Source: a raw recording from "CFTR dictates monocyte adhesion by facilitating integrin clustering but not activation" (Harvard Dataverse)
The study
The authors ask what the chloride channel CFTR, mutated in cystic fibrosis, does in monocyte adhesion and in the integrins that support it. These flow-chamber recordings compare monocytes with or without the chemokine CCL2 and with 0, 10 or 50 uM CFTR inhibitor.

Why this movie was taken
It is one of many fields recorded for that comparison; 'Adherence' names the assay, not what each cell does. Monocytes (source not recorded for this assay) are in a chamber the paper describes as coated with P-selectin and ICAM-1, with CCL2 and 10 uM inhibitor (compound and timing not recorded). No addition during the movie is recorded. One panel of greyscale transmitted light with DIC-like relief; nothing is fluorescently labelled, so integrins cannot be seen. Dark bands at top and bottom appear to be channel walls. Flow is inferred to run right to left; shear stress and time since perfusion began are unknown. 512 x 512 px, about 0.97 um per pixel (inferred); 30 raw frames, 0.1 s apart (inferred), 0 to 2.9 s, without registration or shading correction. Cell density differs between fields.

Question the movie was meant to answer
Under flow, with CCL2 and 10 uM CFTR inhibitor, which monocytes keep their position and which move, and how?

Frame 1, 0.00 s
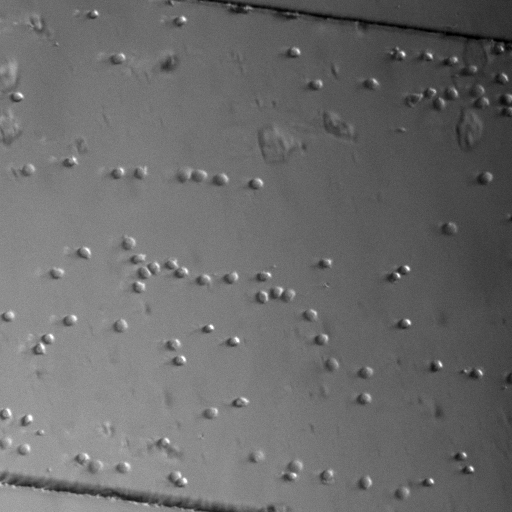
Monocytes under flow are being caught on a surface that stands in for inflamed endothelium. In leukocytes generally, PSGL-1 on microvilli forms brief, force-bearing bonds with P-selectin, so a cell tethers and rolls as bonds break at its rear and form at its front. CCL2, acting through CCR2, can then switch β2 integrins such as LFA-1 into extended, high-affinity forms that grip ICAM-1 and arrest the cell against drag. These cells were also given a CFTR inhibitor, although nothing here reports how far the channel is blocked. In other work, monocytes lacking CFTR activate their integrins but fail to cluster them and adhere poorly [PMC13685610], so firm arrest might weaken while selectin-mediated rolling persists.

At this moment many dozens of monocytes lie at or near the coated floor, mostly single, with some pairs and short strings where cells nearly touch. Such strings could arise when captured cells slow or trap those arriving behind them, but that is a guess. Nearly all cells are compact and round, a few slightly elongated, with no broad lamellipodia, so they have not spread or begun obvious crawling. Some are crisp and others softer, perhaps reflecting different cell sizes or heights. A single frame cannot separate arrested cells from rolling ones, and integrin state is invisible; displacement over the next seconds must decide.

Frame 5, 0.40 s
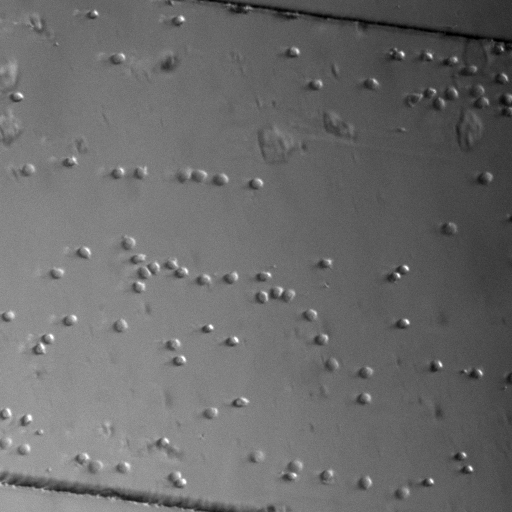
Most monocytes hold against the flow, while a minority creep downstream. In 0.4 s, the cells in the long strings and central cluster, and nearly all of those crowded by the upper wall, keep their positions. Several compact, sharply outlined cells, such as two near the upper wall, an isolated one and the upper member of a pair on the upstream side, and one at mid-channel, shift about 1 to 1.5 µm with the flow, roughly 2 to 4 µm/s. Their neighbours stay put, so this is not stage drift.

Unbound cells set the comparison. Faint streaks parallel to the walls at 0.00, 0.10 and 0.40 s, with two side by side at 0.40 s, are probably free cells smeared by their speed; each covers well over 100 µm within one frame, so free transport exceeds about 1 mm/s. The creepers are several hundred times slower, so the surface must be restraining them. Their pace fits slow rolling, in which P-selectin bonds, perhaps with partly engaged integrins, repeatedly form and release. Sliding or stretching of a tether is also possible, since so short a path shows no clear rotation. The stationary cells are probably integrin-arrested, but 0.4 s cannot exclude a pause between steps. With inhibitor present, holding clearly persists; any loss needs the control fields.

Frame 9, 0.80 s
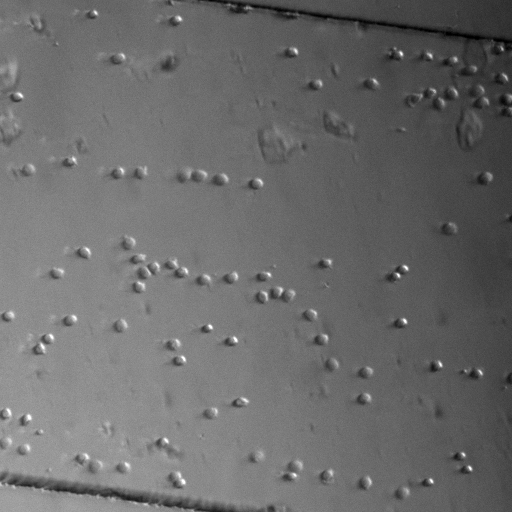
The monocytes remain split between holding and slow creeping, and the same few creepers keep moving. A cell near the upper wall and an isolated one on the upstream side each advance about 2 to 3 µm with the flow in 0.4 s, roughly 5 to 7 µm/s. Another near the upper wall and a compact mid-channel cell move 1 to 2 µm. Their motion accumulates gradually, without a visible jump or release. Continued travel favours slow rolling, with selectin bonds replaced as they break, over one tether stretching to a stop, though rotation remains unresolved.

The long strings, the central cluster and most cells by the upper wall hold for 0.8 s, making brief pauses less likely but not proving integrin arrest. The clearest movers are compact and sharply outlined; perhaps they have less surface contact, but similar-looking cells also hold, so shape does not predict grip. No followed cell clearly detaches, and no new capture is evident. With inhibitor present, holding and slow rolling coexist here.

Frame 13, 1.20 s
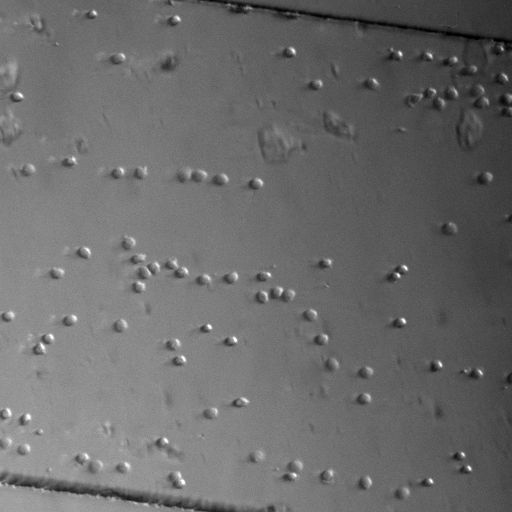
Most monocytes keep their grip, and the creeping minority changes pace cell by cell. The isolated cell just downstream of the upper-wall crowd quickens, covering about 2 µm in 0.4 s, roughly 5 µm/s. Over the same time the next cell along that wall and the isolated upstream cell slow to about 1 to 1.5 µm, and the compact mid-channel cells and a few small cells near the lower wall shift by less than 1 µm. Opposite changes at the same moment argue against a general fall in flow. Gradual recruitment of ICAM-1 bonds could slow individual cells, but it is not happening in all movers at once.

The creeper at the edge of the upper-wall crowd gives the first sign of rotation. As its body advances about 1 µm, two small bumps on its surface blur for an instant near 1.1 s; one is then lost from its leading edge and the other lies 2 to 3 µm further forward on the cell. A forward turn of this kind is expected of a rolling cell rather than one sliding or stretching a tether, though membrane remodelling or a lost particle could contribute. The strings, the central cluster and the elongated cell below mid-channel hold without visible spreading, so their grip does not require a flattened shape. I see no clear capture or detachment; adhesion with inhibitor present remains graded, from holding to slow rolling.

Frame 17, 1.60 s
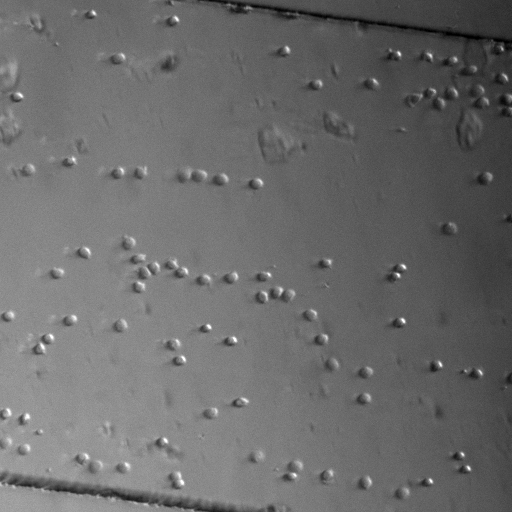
One monocyte loosens its grip and speeds up while most neighbours hold. A compact, isolated cell near the upper wall, just downstream of the crowd there, travels about 5 µm in 0.4 s, faster than any creeper measured so far. Most of that path falls in the last 0.3 s, when it reaches about 14 to 18 µm/s. It follows the slope of the walls, as drag-driven motion should, and it does not leave the surface, so rolling on fewer or shorter-lived bonds is more likely than detachment. Neutrophils rolling on P-selectin make similar forward jumps when a load-bearing tether breaks [PMC4928115]. Loss of such a bond, or locally sparse P-selectin, could explain this surge; nothing here ties it to CFTR inhibition.

The upper member of the upstream pair creeps about 2 µm, the cell at the edge of the upper-wall crowd about 1 µm, and the compact mid-channel cells about half a micron. The strings and central cluster stay put through 1.6 s, strengthening the case for firm arrest, probably integrin-mediated. Slowing is therefore not general across the movers.

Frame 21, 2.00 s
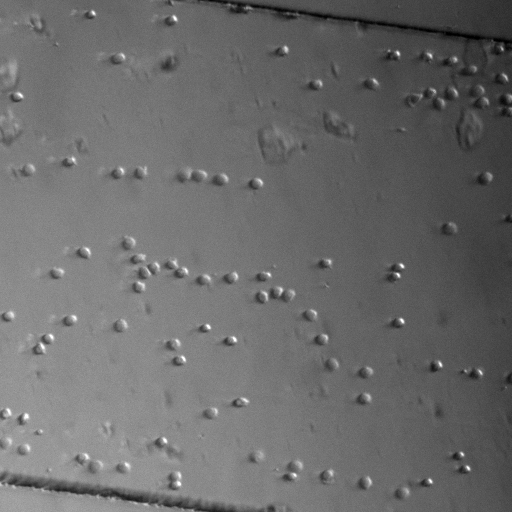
The monocyte that sped up brakes again without leaving the surface: its surge lasts about one frame longer, then it creeps at roughly 3 µm/s, and both isolated cells near the upper wall, downstream of the crowd there, cover only about 1.5 to 2 µm in 0.4 s. A burst followed by slow creep fits stop-and-go rolling, where losing a load-bearing bond lets drag win until new P-selectin bonds, perhaps helped by ICAM-1 binding, catch the cell. A denser patch of ligand would act the same way.

Neighbours that lie against each other grip differently. The upper member of the upstream pair moves about 2 µm alongside a lower partner that shifts by no more than measurement error. The lower cell of a pair by the lower wall now goes faster still, about 3 µm or 8 µm/s, swinging downstream around its fixed neighbour. Nearly equal local flow suggests that bond number or integrin state differs from cell to cell, though contact could also help or hinder motion. The strings and central cluster still hold at 2.0 s, with no clear capture or detachment.

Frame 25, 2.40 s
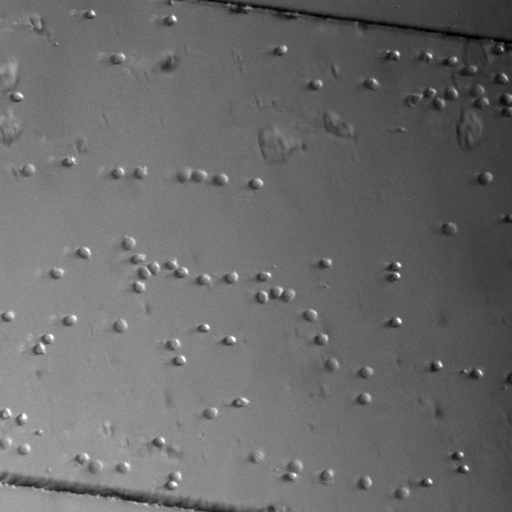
The rolling monocytes keep renewing their grip at different rates, and two pairs now show it most clearly. The lower cell of the pair by the lower wall travels about 4 µm downstream in 0.4 s, roughly 10 µm/s, around a neighbour that stays fixed, and the two still seem to touch. The upper member of the upstream pair advances 2 to 3 µm and is now almost level with its anchored partner. Contact therefore does not stop either mover. Drag may be pivoting each around its neighbour while P-selectin bonds turn over beneath it; adhesion between the two cells could also steer this.

The isolated upstream cell and a compact one near the lower wall each move 2 to 3 µm, while the small mid-channel cells manage about 1 µm. The upstream cell has quickened since 1.2 s, which argues against steady integrin engagement in it. The strings, central cluster and most of the upper-wall crowd still hold at 2.4 s, probably through integrins.

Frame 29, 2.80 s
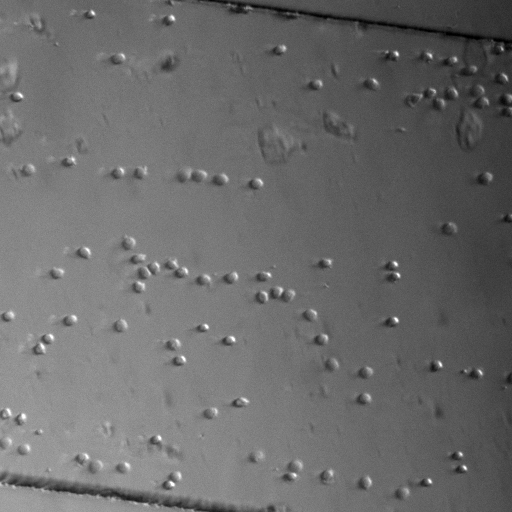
The mobile monocytes keep rolling, and those beside anchored partners move independently of them. The upper member of the upstream pair advances about 3 µm in 0.4 s, roughly 8 µm/s, passing its stationary partner by small successive advances. Now that it has drawn level, its path runs nearly along the flow and the gap between the two widens slightly, so continued pivoting about the partner looks less likely than rolling past. In the lower-wall pair, the mover slows to about 6 to 7 µm/s, also heads along the flow, and the two cells are drawing apart.

A compact cell just downstream of the lower-wall pair quickens, covering about 3.5 µm or 9 µm/s, and the isolated upstream cell covers about 3 µm. The two downstream of the upper-wall crowd make only 1 to 2 µm. These differing speeds fit uneven P-selectin bond turnover, although ligand density could also differ.

The strings and central cluster hold through 2.8 s, consistent with integrin arrest, which is not directly visible. Firm holding thus persists with inhibitor present; whether CFTR inhibition enlarges the rolling minority requires the control fields.

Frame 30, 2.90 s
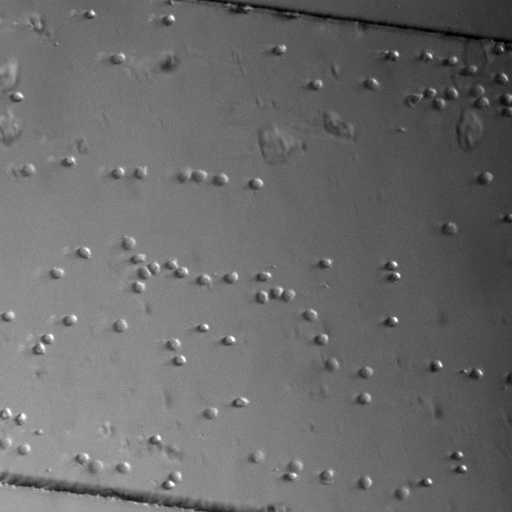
The monocytes end the recording as they began, with most holding firm and a minority rolling slowly. Only 0.1 s separates these frames, so little can accumulate: the upper member of the upstream pair, the isolated upstream cell below it and the compact cell downstream of the lower-wall pair each advance about half a micron downstream, while the pair's anchored partner stays put. The cells in the strings and central cluster do not measurably move, and I see no clear capture, detachment or spreading.

Across 2.9 s, the sustained but uneven travel of the movers, including one burst that braked again, best fits P-selectin bonds breaking and re-forming under load. The holders probably add integrin–ICAM-1 bonds, but neither the bonds nor the integrin state can be seen here. Both behaviours therefore occur with CCL2 and 10 µM inhibitor. Whether reduced CFTR activity moves cells from arrest toward rolling needs fields with CCL2 and no inhibitor or 50 µM inhibitor, and longer tracking.

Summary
Monocytes under flow are held on a surface that mimics inflamed endothelium. In leukocytes generally, P-selectin bonds support tethering and rolling, and chemokine-activated integrins grip ICAM-1 to arrest the cell. From 0 to 2.9 s about four in five of the cells followed (71 of 87), including the strings and central cluster, shift by less than 0.5 µm and do not visibly spread, probably held by integrins. Sixteen creep in the inferred flow direction. The fastest five cover about 11 to 14 µm, averaging 4 to 5 µm/s, and the others about 1 to 8 µm. Unbound cells, seen as streaks, pass at more than about 1 mm/s, so even the movers are strongly restrained.

Their grip fluctuates. One cell near the upper wall surges to about 18 µm/s from 1.3 to 1.7 s, then slows to about 3 µm/s. A cell toward the lower wall moves only 1 to 2 µm by 1.6 s, then about 7 µm by 2.9 s. In two pairs, one cell passes its fixed partner. The cell at the edge of the upper-wall crowd carries surface bumps that move forward over its body as it advances, and the inner texture of several other movers changes while holders keep theirs. This supports slow rolling as bonds break and re-form, although clear rotation was seen in only one cell. No followed cell clearly detached, arrived or spread.

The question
This movie answers it for the positions and leaves the cause open. Comparing 0.00, 0.80, 1.60, 2.40 and 2.90 s clearly separates holders from movers: both long strings, the central cluster and nearly all of the upper-wall crowd keep position. Movers include two isolated cells near the upper wall, the upper member of the upstream pair, the isolated cell below it, the lower-wall pair's mover and several smaller displacements elsewhere. They creep unevenly downstream, with surges and slowing, most consistent with rolling. Another field of the same run overlaps this one, and all 30 holders that could be compared sit within about 2 µm of the same places, whereas no more than one or two of the eight movers there might still be near theirs; the holders' arrest therefore outlasts 2.9 s, by an unknown time. In three fields without CCL2, two with no inhibitor and one with 50 µM, most cells creep, against a small minority here and in two other fields of this condition. That points to CCL2 as what turns rolling into holding, and 10 µM inhibitor does not abolish it. Cell density also differs, and no CCL2 field without inhibitor or with 50 µM was compared, so an effect of CFTR inhibition remains undecided. Bonds and integrin state cannot be seen.

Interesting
First, movers are smaller and crisper than holders: among isolated cells their median outlined area is about 15% less (13 against 51), with stronger edge contrast, though some compact cells hold. Smaller cells may have less contact, holders may have begun to flatten, or the movers may be another monocyte subset or contaminating leukocytes; height above the floor could also alter their appearance. Confidence is moderate for the difference, low for its cause. Measure size against speed in more fields, then label CD14, CD16 and lineage markers.

Second, the cell toward the lower wall goes from almost still to about 9 µm/s after 2.4 s. Grip may fail progressively as load-bearing bonds are lost, or the cell may reach sparser ligand. I am confident of the acceleration, not its cause. Track longer with integrin-activation reporters, ligand maps and blocking antibodies.

Third, both pair movers leave the flow direction while skirting their partners, by about 5 µm at the lower wall and 2 to 3 µm in the upstream pair, then run along the flow once past; most isolated movers deviate by less than 1 µm. Steric deflection explains this most simply, and weak cell–cell adhesion could add to it. Confidence is high for the paths, low for adhesion. Image faster, and block PSGL-1 or L-selectin on the monocytes.

